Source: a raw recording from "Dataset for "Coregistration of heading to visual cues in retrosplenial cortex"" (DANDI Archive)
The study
Awake mice are head-fixed in a round, air-floated chamber with visual cues on its wall. Heading relative to the wall changes as a motor turns the chamber, the mouse moves it, or the mouse itself is turned. Calcium activity is imaged in retrosplenial cortex, in local excitatory neurons or incoming axons, to ask how the sense of heading relates to visual landmarks.

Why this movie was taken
It is one of many recordings, not chosen for its content. A motor turns wall and floor around male mouse SKKS088; the star-and-bar pattern repeats every 180 degrees. Excitatory neurons express GCaMP6s (Slc17a7-Cre; brighter when calcium rises with firing). One grayscale panel, 1.36 µm per pixel, about 650 µm across; 150 frames, 0.4 s apart, 0 to 59.6 s (10 frames/s assumed; the file states about 20). Logged heading starts at 301 degrees, completes a full turn at 13.8 s, and stays at 9 degrees from about 16.5 s to the end. This is an excerpt of the first rotation block, said to be lit; cue positions are not recorded. Four raw frames are averaged per frame, cropped, lightly smoothed, with sideways motion corrected; focus shifts and bleaching are not. Contrast is fixed.

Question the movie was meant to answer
Does the activity of individual neurons vary with heading relative to the wall cues, and how does it compare while the chamber turns and while heading is constant?

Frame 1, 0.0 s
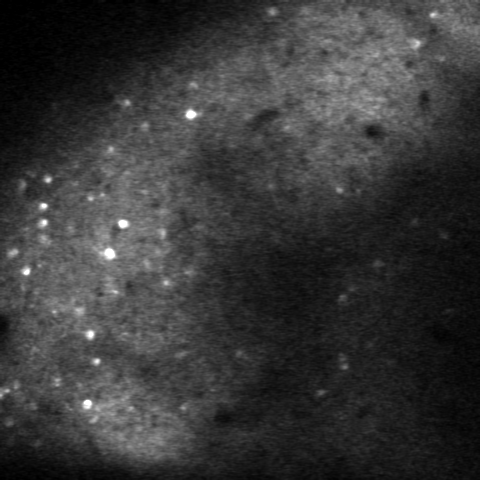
The retrosplenial cortex is being filmed through its excitatory neurons, which combine landmark vision with a sense of heading. From other work, this area receives visual input and head-direction signals from the anterior thalamus and postsubiculum, and some of its cells fire over a limited range of headings. As the motor carries the wall around the mouse, landmarks sweep past while its head stays still, so heading changes relative to the cues without the vestibular drive of a real turn. Because the pattern repeats every 180 degrees, a neuron driven by the cues alone could respond twice per turn, whereas one following a unified heading estimate should respond once.

At the start, with heading logged at 301 degrees, GCaMP6s is bright in only about a dozen compact, soma-sized spots, mostly in one part of the field, amid a diffuse glow from neuropil, the mesh of dendrites and axons. This fits sparse cortical firing, with most somata too low in calcium to stand out. Dark ovals are probably blood vessels, and the broad dim region probably reflects vessel shadow or uneven depth or expression, so it need not be silent. A single frame cannot separate recent firing from high resting fluorescence; cells that rise and fall with heading will be the informative ones.

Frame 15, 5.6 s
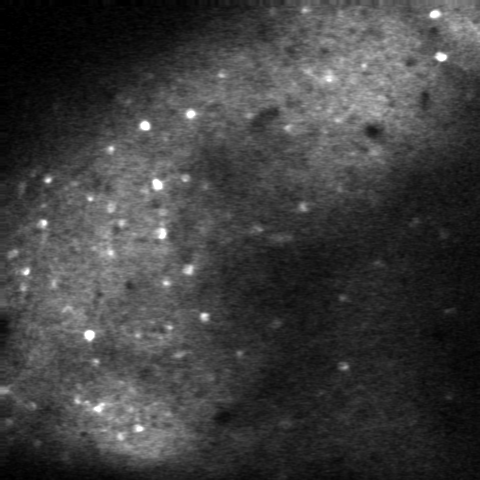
The active set of excitatory neurons is turning over as the wall moves, with some cells falling quiet while others begin to fire. Two of the brightest somata at the start fade progressively over about 5 s, as does one cell in the small column near the field's edge. Meanwhile a neighbour of the fading pair brightens by 2.8 s and stays bright, and several others join it by 4.8 s, including one in the far corner. Another, dim until then, is among the brightest by 5.6 s.

Cells tens of micrometres apart change in opposite directions while vessels keep their outlines, so a focus shift is unlikely to explain it all. The neuropil is not steady: it rises briefly near 2.0 to 2.4 s, dips by 3.2 s, then climbs by about a quarter to 5.6 s, so the network as a whole is becoming more active. GCaMP6s rises quickly but decays over a second or more, so the fading lags behind the drop in firing.

This staggered hand-over is what heading-tuned cells would produce; the log puts the wall about 150 degrees on from its start. Running, arousal or spontaneous activity could also produce it. A stronger test is whether the starting cells return after a half turn or only after the full turn at 13.8 s.

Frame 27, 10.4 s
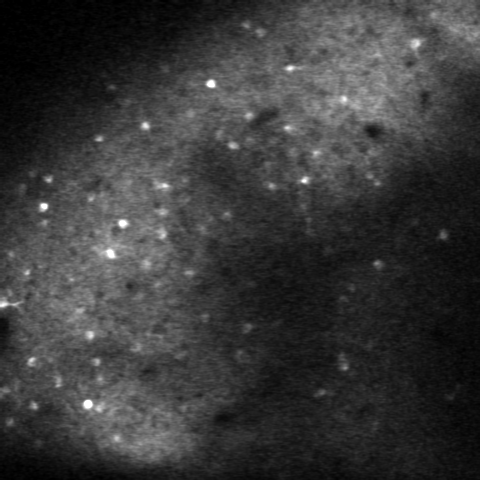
The retrosplenial network has handed activity on again, and some starting cells have come back. The two somata that faded first recover by about 7 s, and one edge-column cell climbs from near background to very bright between 6.0 and 8.0 s. A soma near the lower neuropil patch, bright at the start and dark by 5.2 s, turns on again by 7.2 s and stays bright. The half turn fell at 6.9 s, so these returns would suit cue-repeat firing, but one pass cannot establish tuning. Meanwhile two far-corner somata bright at 5.6 s fade within about 3 s, several cells nearer the middle of the active zone dim, and the bright cell above the lower patch declines only from about 10 s.

At 8.8 s about two dozen cells, many of them around the central vessel, switch on almost together, and the neuropil peaks by 9.2 s. Vessels and the small dark shadows keep their contrast, so this looks more like a shared burst than a focus shift.

If cue repeats drive the 5.6 s set, it should return near 12.5 s. A branched process, probably a dendrite, appears only at 10.4 s; calcium entry or a focus change could explain it.

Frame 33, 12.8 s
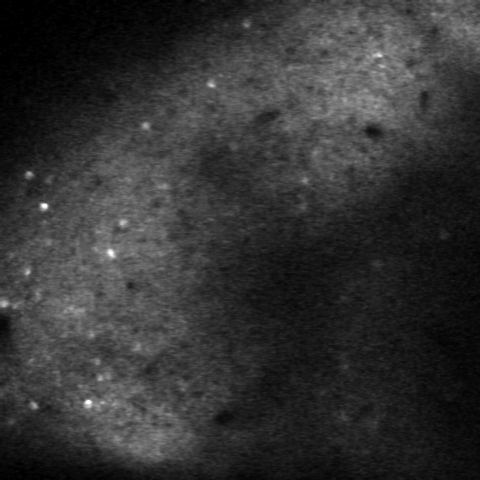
The retrosplenial excitatory population is quieting: many somata around the central vessel and across the dim region lose fluorescence together, mostly between 10.4 and 12.0 s. The decline is graded and the neuropil falls with it, by about a tenth since 10.4 s and a quarter since its peak at 9.2 s, while vessels keep their outlines. It therefore looks like GCaMP6s decay after firing stops, in somata and in the dendrites and axons around them, rather than a sudden focus shift, though slow axial drift remains possible. Such a shared rise and fall suggests a common drive around 8.8 s, perhaps from movement or arousal. The branched process fades too, which also suits falling calcium.

Not every cell follows. Three bright somata stay prominent, though somewhat dimmer, so they probably fire longer. In the edge column, one cell brightens by 12.0 s as its neighbour fades, and a small structure in the upper neuropil also lights up, so some activity is cell-specific.

No broad reactivation is visible near 12.5 s, giving little support for a population-wide half-turn repeat.

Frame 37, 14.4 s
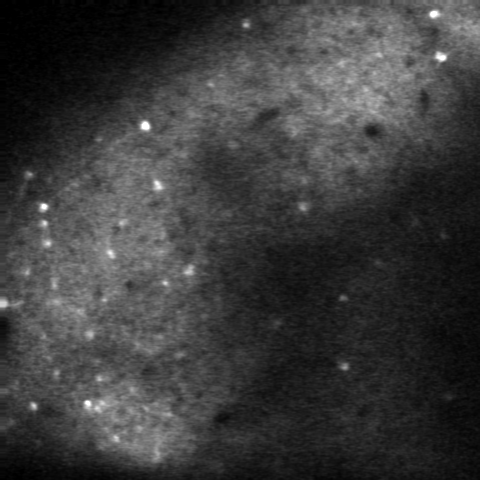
The retrosplenial population is becoming active again as the chamber completes its first turn, after the lull at 12.8 s. Recruitment begins one cell at a time: two far-corner somata switch on in sequence, one from 13.2 s and the other mainly by 14.0 s, while an edge-column cell climbs over the same period. By 14.4 s a broader group joins within one frame, including the upper-edge soma, a neighbour below it, and cells beside and within the dim region. The neuropil brightens by about a tenth in that step. Meanwhile, several somata bright at 12.8 s fade, so the active set is changing, not simply growing.

The staggered risers fit heading-dependent firing. The abrupt group is more like a shared burst, since somata and neuropil rise together. Vessels look unchanged, arguing against a large focus shift.

Heading is now back near its starting range, but one return cannot separate tuning from coincidence. The far-corner pair is the one active near 5.6 s, and it argues against a simple heading sequence: the two cells now switch on in the opposite order, after gaps of roughly 8 and 10 s that match neither a half nor a full turn well.

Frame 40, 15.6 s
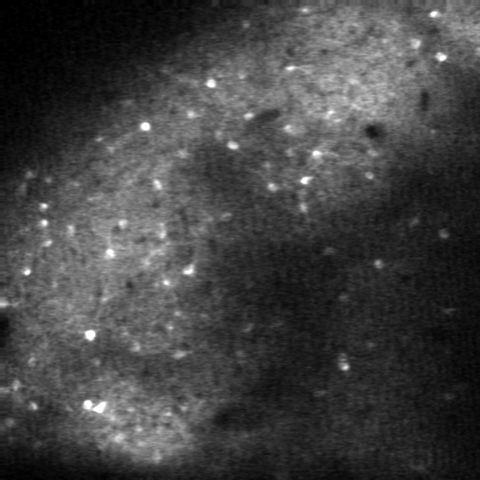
The retrosplenial population is entering a broad burst while the chamber is still turning, in two phases. A few cells rise over successive frames: one soma above the lower neuropil patch climbs from faint to very bright by 15.2 s, and one of the close pair within the patch brightens through 15.6 s. Between 15.2 and 15.6 s, many somata around the central vessel then appear almost together. Meanwhile the upper-edge soma and the top edge-column cell dim.

The staggered risers could be heading-driven, but such abrupt co-activation suggests shared input. That input could be the cue pattern itself: 19 of the 26 cells that switched on together at 8.8 s do so again from 15.2 to 16.0 s, about twice the overlap expected by chance, and logged heading has moved 182 degrees between the two events, one repeat of the wall pattern.

The repeat is incomplete, however. At 2.0 s heading was the same as at 15.6 s, yet only a weak, brief rise occurred and just 3 of the 26 cells joined it. Movement or arousal could therefore have recruited the same assembly twice by coincidence. Whether these cells stay active after rotation stops near 16.5 s will be informative.

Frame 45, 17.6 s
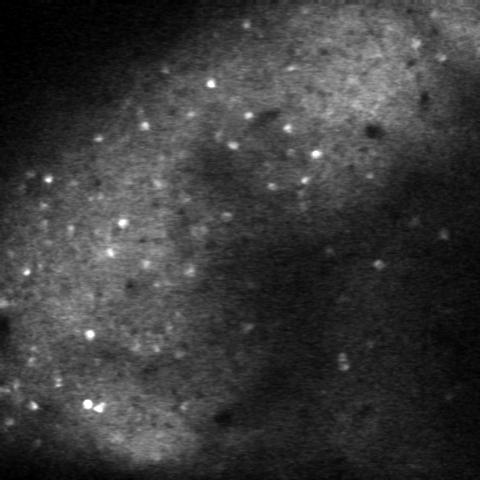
The retrosplenial population is winding down from its shared burst as rotation ends, leaving a smaller, partly different active set. Many somata lose fluorescence gradually, including two in the far corner, the edge-column cells and several along the central vessel. Some dim by 16.0 to 16.4 s, before or around the stop near 16.5 s, so stopping probably did not trigger all of it; GCaMP6s decay after a brief burst would also look like this. The neuropil, however, stays near its peak until 16.4 s and loses about a tenth by 17.6 s, so the collective decline begins just after the chamber halts, which leaves a contribution from lost visual motion possible.

Other cells rise instead. One in the middle of the active zone brightens by 16.0 s, as do two beside the central vessel, while another above the edge column climbs to prominence by 16.8 s. These stay visible at the fixed heading, as do several long-active somata, which heading-tuned firing could explain, but slow decay or internal state could too.

A regular ripple crosses nearly signal-free background at 16.0 s, so it more likely reflects electrical interference than mouse movement.

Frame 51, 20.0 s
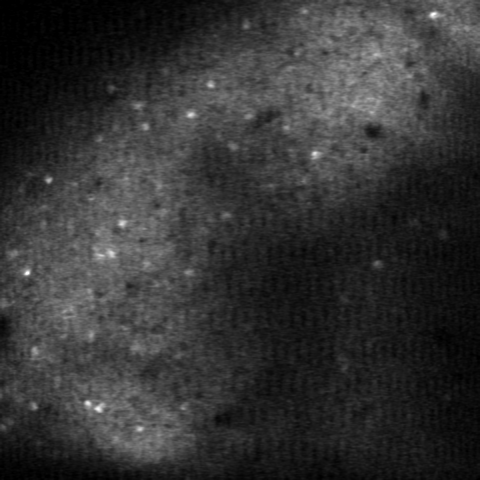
With the wall now stationary, the retrosplenial population keeps quieting, yet individual excitatory neurons still start new calcium episodes. Many somata fade smoothly over about 2 s, including the bright cell above the lower neuropil patch, one of the close pair within it and the group along the central vessel. Vessels hold their shape, so this looks like GCaMP6s decay after the burst rather than a focus change.

Against this decline, a soma in the lower patch switches on by 18.4 s, peaks around 18.8 s and then dims. A cell beside a long-active one in the middle of the active zone appears by 18.0 s, and another above the central vessel strengthens by 18.4 s. In the far corner, one soma fades after 18.8 s as its neighbour lights up by 19.2 to 19.6 s.

All this occurs at one heading, so staggered hand-over does not require rotation. That weakens my earlier reading of it as likely heading tuning; internal state, running or ongoing network activity probably contribute. Somata that stay bright, such as one near the lateral edge of the active zone, remain compatible with tuning to this heading.

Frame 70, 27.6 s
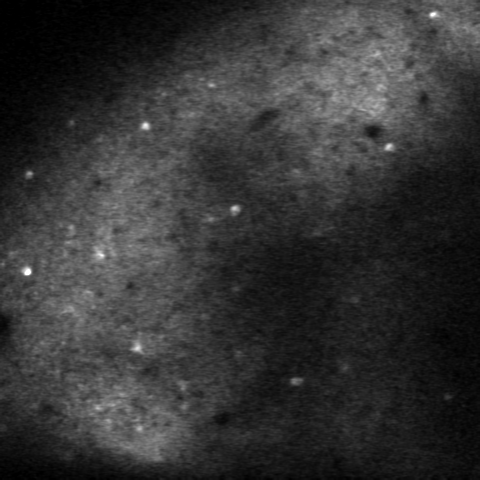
With heading still fixed, the retrosplenial network falls into a deep lull and then re-emerges with a largely different set of active neurons. Most cells lit at 20.0 s, including the close pair in the lower neuropil patch, fade progressively, as expected of GCaMP6s decay once firing stops. Neuropil and somata reach their lowest level of the recording so far near 21.6 s, with only a handful of cells active where about forty were active just after the stop. By 24.0 s a star-shaped soma above the lower patch is bright. A cell at the border of the dim region and one beside a vessel emerge by then and strengthen by 25.2 s, and another at the outer edge of the active zone joins by 26.4 s. Most remain bright to 27.6 s, which implies sustained or repeated firing rather than one brief burst.

The lateral-edge soma also dims, then switches back on within one frame at 23.6 s, so I should correct my view that it stays steadily bright: heading alone cannot explain its activity. Internal state or running could probably gate such cells. Vessels and the dark cell-sized shadows persist across the lull, so the change of cells is not simply a new focal plane, although slow axial drift remains possible.

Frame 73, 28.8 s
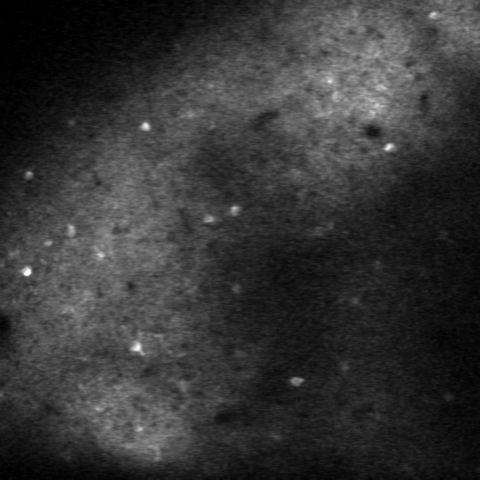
At an unchanged heading, the retrosplenial network keeps exchanging active neurons, a few cells at a time rather than in a shared burst. The dim partner of the soma at the border of the dim region brightens steadily from 28.0 s, while that soma declines slightly. The star-shaped soma above the lower patch strengthens by 28.4 s, and short processes become clearer around it, probably its proximal dendrites. Two cells inward of the lateral-edge soma also rise, as do two spots in the upper neuropil from about 28.4 s. Meanwhile, the upper-edge soma dims by 28.8 s and a small structure in the upper neuropil fades.

Such opposite changes suggest cell-specific firing, with GCaMP6s decay in those falling quiet, and again show that turnover does not need moving cues. However, several vessels change outline slightly, so a small focus shift could contribute to the newly visible processes and faint cells. The lateral-edge soma and the one beside the vessel stay bright, consistent with sustained or repeated firing.

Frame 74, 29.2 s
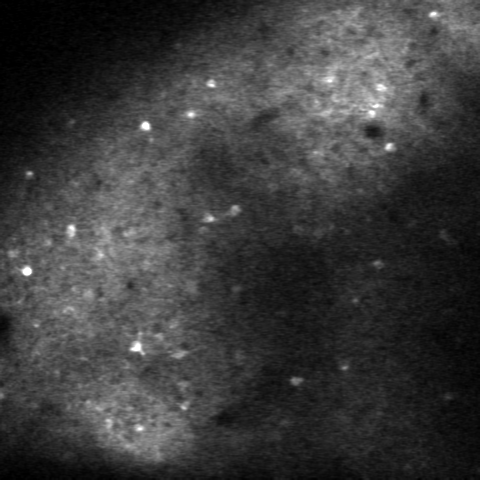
The retrosplenial population shifts from piecemeal turnover to an abrupt, widespread burst, although the wall has been still for more than 12 s. Within one 0.4 s step, many somata brighten together: two along the outer border of the active zone, several in the upper neuropil near the round vessel, others around the star-shaped soma and in the lower patch, and a few in the dim region. The neuropil also glows about a tenth brighter, which would fit synchronous activity in dendrites and axons.

Such co-activation suggests shared input, perhaps from arousal, movement or internally generated network activity. It shows that a shared burst needs no cue motion. It does not by itself settle the bursts at 8.8 and 15.6 s, because the cells differ: only 2 of the 26 that switched on at 8.8 s join this one.

Vessels and the small dark shadows of cell bodies keep their contrast through the step, so no focus shift large enough to create the burst is evident, though a small axial movement cannot be excluded. A faint process now visible between the pair bordering the dim region could be calcium in a dendrite or such a movement. Gradual, GCaMP6s-like decay in the new cells would favour a true burst.

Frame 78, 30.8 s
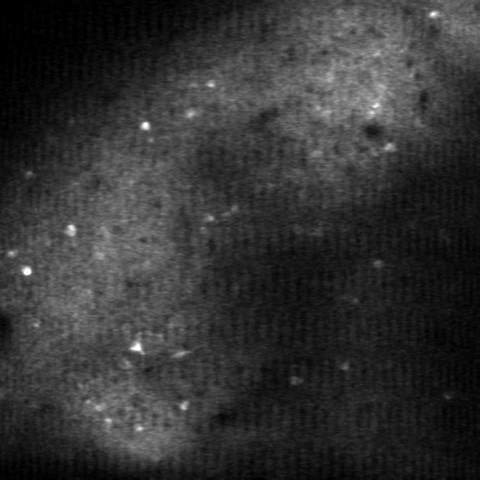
The retrosplenial burst is subsiding at the same heading, while a few excitatory neurons carry activity on. Several participants lose fluorescence over successive frames, including the pair bordering the dim region, cells along the outer border and a dim-region soma that holds until about 30.0 s. The neuropil glow is gone within 0.8 s, but the strongly recruited somata typically still hold about three quarters of their rise then. This fits GCaMP6s decay and supports a real shared burst. Two upper-neuropil somata lose most of their smaller rise within 0.4 to 0.8 s, which could mean a brief, weak response or a slight axial movement.

Just below the star-shaped soma, a neuron lights up as a ring at 29.6 s and then fades steadily through 30.8 s. The ring suggests GCaMP6s in the cytoplasm around a darker nucleus, and its timing suggests a brief volley of firing. In the lower patch, three somata strengthen by 30.4 s, so recruitment continues locally. The star-shaped and lateral-edge somata stay bright, consistent with sustained firing.

A thin process on a neighbouring elongated cell comes and goes, through either dendritic calcium or slight focus fluctuation.

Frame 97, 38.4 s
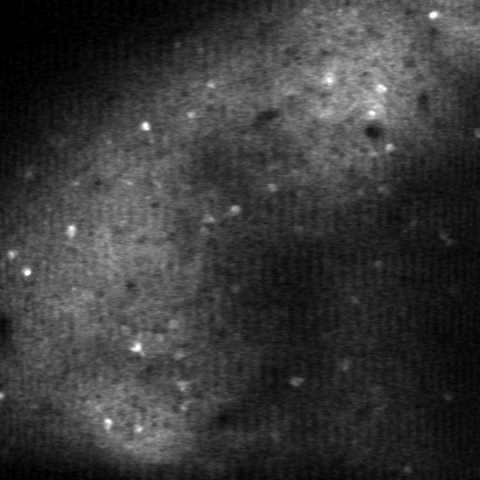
At a fixed heading, retrosplenial neurons pass through a partial lull and then resume firing, with many of the same cells returning. The star-shaped soma, another above the lateral-edge soma and one in the lower patch dim to a low point near 34.4 to 36.0 s, then brighten together by 37.2 s. This shared dip and return could reflect network state or arousal. Focus may contribute, since the star-shaped soma also blurs, but the lateral-edge soma stays bright throughout, so a field-wide loss of signal is unlikely.

Against this lull, a neuron beside the star-shaped soma appears by 33.2 s and fades smoothly over about 4 s, as expected of a brief volley followed by GCaMP6s decay. The inner member of the pair bordering the dim region strengthens by 37.2 s, and two upper-neuropil somata become prominent only by 38.4 s.

Recurrence without any heading change further suggests that repeated episodes alone cannot identify heading tuning.

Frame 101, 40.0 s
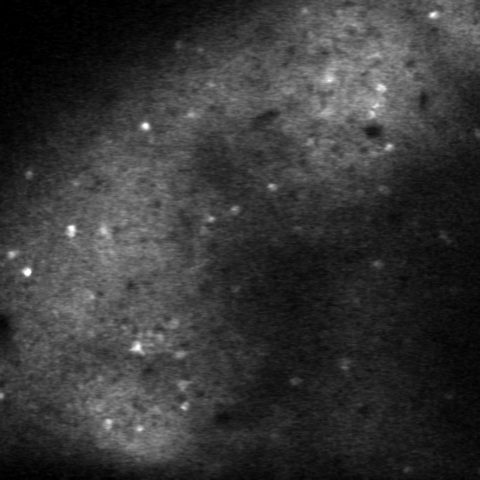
At a fixed heading, the retrosplenial network returns to piecemeal turnover, with neurons joining and leaving one at a time rather than in a shared burst. A soma at the inner margin of the lower patch rises mainly by 39.2 s and stays bright to 40.0 s, while another within that patch dims gradually from 38.8 s, as expected of GCaMP6s decay. Of the pair bordering the dim region, one dims as its partner becomes slightly clearer, and a cell just above them brightens from about 39.2 s. A dim-region soma fades by 40.0 s, just as a new one appears inward of the soma above the lateral-edge cell.

The lateral-edge, star-shaped and upper-edge somata stay bright, probably through sustained or repeated firing. Opposite changes between neighbours favour cell-specific activity. However, small dark ovals, some perhaps quiet cell bodies or nuclei, sharpen near the star-shaped soma, and a faint process appears at 40.0 s, so a slight focus shift could contribute to the newest or faintest signals.

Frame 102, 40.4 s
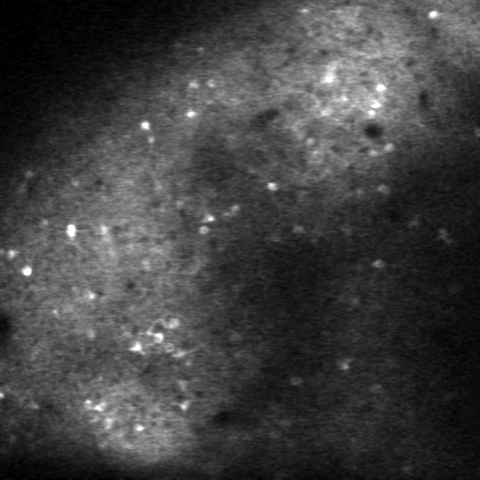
The retrosplenial network breaks from piecemeal turnover into another abrupt, widespread burst, nearly 24 s after the wall stopped. Within one 0.4 s step, excitatory neurons brighten along the outer border of the active zone, near the round vessel, around the star-shaped soma, in the lower patch and, more weakly, in the dim region. The neuropil glows about a fifth brighter, fitting synchronous activity in dendrites and axons. A similar burst came about 11 s earlier at this same heading and recruited a partly overlapping set, so a shared drive that recurs without cue motion is likely, perhaps arousal, movement or internal network activity.

No clear focus change accompanies it: the larger vessels and the small dark shadows of cell bodies keep their contrast, and a few cells dim, so the change is not a uniform gain in brightness either. The elongated cell near the star-shaped soma shows its thin process, as it did around the last burst, and a cell bordering the dim region appears as a ring. Calcium entry into dendrite and cytoplasm could produce both, as could a slight movement of the brain during the burst; the rate at which the new cells fade will help separate them.

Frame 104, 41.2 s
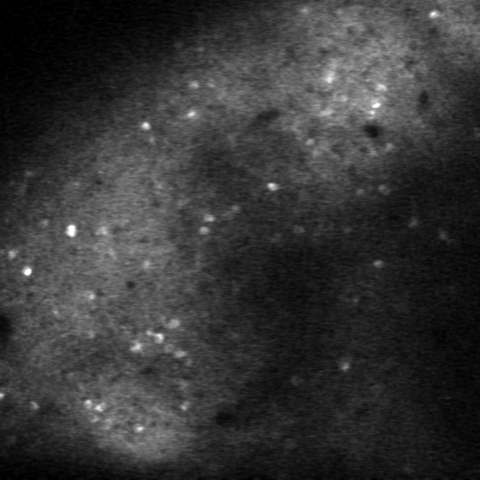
The shared rise splits into two time courses: the neuropil glow falls back to its earlier level within 0.8 s, while the recruited excitatory somata decline more slowly. Many of the faintest spots vanish with the neuropil, and one lower-patch soma has already faded by 40.8 s. A soma near the round vessel, cells along the outer border and the outer member of the pair bordering the dim region dim in steps. The strongly recruited somata, however, typically keep about three quarters of their rise at 41.2 s, as GCaMP6s decay after a real volley would predict. Brief synchronous input to dendrites and axons, followed by slow clearance of calcium signal in the cells that fired, would give this pattern.

The elongated cell's thin process persists at 40.8 s and is gone by 41.2 s, when neighbouring ring outlines also blur. Falling calcium explains this as well as a slight shift of the tissue would, since vessels and dark shadows show no matching change.

The star-shaped soma begins to weaken. The lateral-edge soma and the one above it stay bright, and a small cell beside the lower patch peaks one frame after the burst, at 40.8 s, and remains, so not every cell follows the decline.

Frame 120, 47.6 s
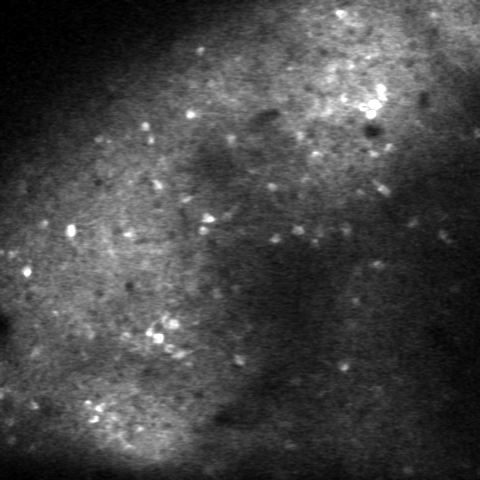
With heading still fixed, the retrosplenial network settles, gives a smaller shared rise at 43.2 s, and then bursts more strongly than at any earlier time. A soma between the round vessel and the dim region fades progressively by 44.4 s, as expected of GCaMP6s decay, and the soma above the lateral-edge cell dims before recovering. The star-shaped soma, one of the steadiest cells since 24 s, fades smoothly from 40.8 s to near background. Beside the round vessel, one neuron brightens by 44.4 s, partly declines, and stays visible with a neighbour through 46.4 s.

The burst itself comes mostly in one step, from 47.2 to 47.6 s. That small group becomes the brightest in the field as cells next to the faded star-shaped soma, in the lower patch and along the dim region's border brighten together, and the neuropil glows about a quarter brighter. This fits shared recurrent or arousal-related drive. Gaps of about 11, 3 and 4 s since 29.2 s show that such rises recur irregularly without cue motion.

The soma at the upper edge of the far corner, bright until about 41 s, takes little part, so participation is selective. Vessels and dark cell shadows keep their contrast, so focus is unlikely to account for the burst.

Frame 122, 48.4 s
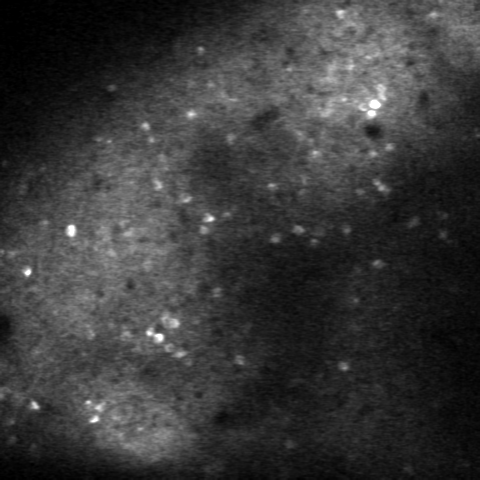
The retrosplenial burst subsides over the next second at the same fixed heading, leaving a smaller group of excitatory neurons bright. The neuropil glow is almost back to its earlier level by 48.4 s, and the upper members of the group by the round vessel fade while the two somata nearest the vessel stay bright. A neuron inward of the soma above the lateral-edge cell dims into the neuropil, whereas those two edge somata hold their signal. Across the recruited somata about two thirds of the rise remains at 48.4 s, as expected of GCaMP6s decay after a brief volley, with continued firing or high calcium in the persistent cells.

The small cell beside the lower patch does not follow this course. It doubles its signal from 47.6 to 48.0 s, as the burst wanes, and remains bright at 48.4 s; it also peaked one frame late in the 40.4 s burst and then faded over about 2 s. That repeated delay and slow decay suggest firing that trails the shared drive, although one recording cannot say why. The process beside the pair bordering the dim region gives way to a ring at 48.0 s, then mostly vanishes; calcium in that cell or a slight movement could explain it.

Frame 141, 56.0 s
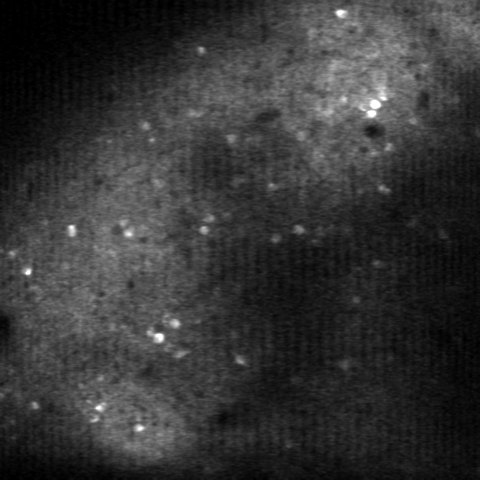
At an unchanged heading, the retrosplenial network falls into a run of shared rises, layered over slow, cell-specific turnover. Neuropil and many somata brighten together within one frame at 49.6, 51.2, 52.8 and 54.4 s, and each time the neuropil sinks back before the next, so after the 47.6 s burst the drive recurs every 1.6 to 2 s. Each step lifts the neuropil by about 15 to 25%, and the recruited somata decay between steps. Vessels and dark cell shadows persist, so a rhythmic focus shift is not evident, though a small one cannot be excluded. Repeated arousal, movement or recurrent cortical activity could drive it.

The slower changes are better evidence of individual firing. A neuron inward of the soma above the lateral-edge cell strengthens by 52.0 s, and one within the lower patch is bright by 53.6 s; both remain so at 56.0 s. Another soma at the upper edge, dim before 47.6 s, is now bright and stays so, while the far-corner one stays faint. Meanwhile, an outer-border soma and a dim-region soma fade by 53.6 s, and the inner member of the pair bordering the dim region overtakes its partner.

The two somata beside the round vessel stay prominent, suggesting sustained firing. Because the cues are still, internal state or ongoing network activity probably drives this turnover.

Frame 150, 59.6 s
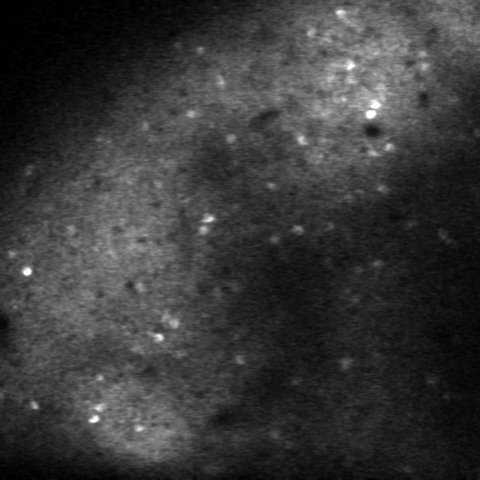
The retrosplenial network ends the recording by exchanging active neurons again at its fixed heading, after one more modest shared rise at 56.4 to 56.8 s. The soma above the lateral-edge cell and its inward neighbour fade over the last 3 s, as expected of GCaMP6s decay when firing stops. The lateral-edge soma stays bright throughout, so neighbouring cells part ways without any cue motion. The cluster that took over beside the now dark star-shaped soma also weakens, while in the lower patch one soma dims as another stays bright. An upper-neuropil soma lights up by 56.8 s and persists, and in the pair bordering the dim region the dimmer partner overtakes the other from about 58.4 s.

A few somata, including one below the oblique vessel, sharpen at 59.6 s, so slight focus change may contribute there.

About 43 s of turnover at one heading suggests strong drive from internal state or ongoing network activity. With scarcely more than one turn filmed, heading tuning remains possible but unproven; repeated turns and movement records would be needed to separate the two.

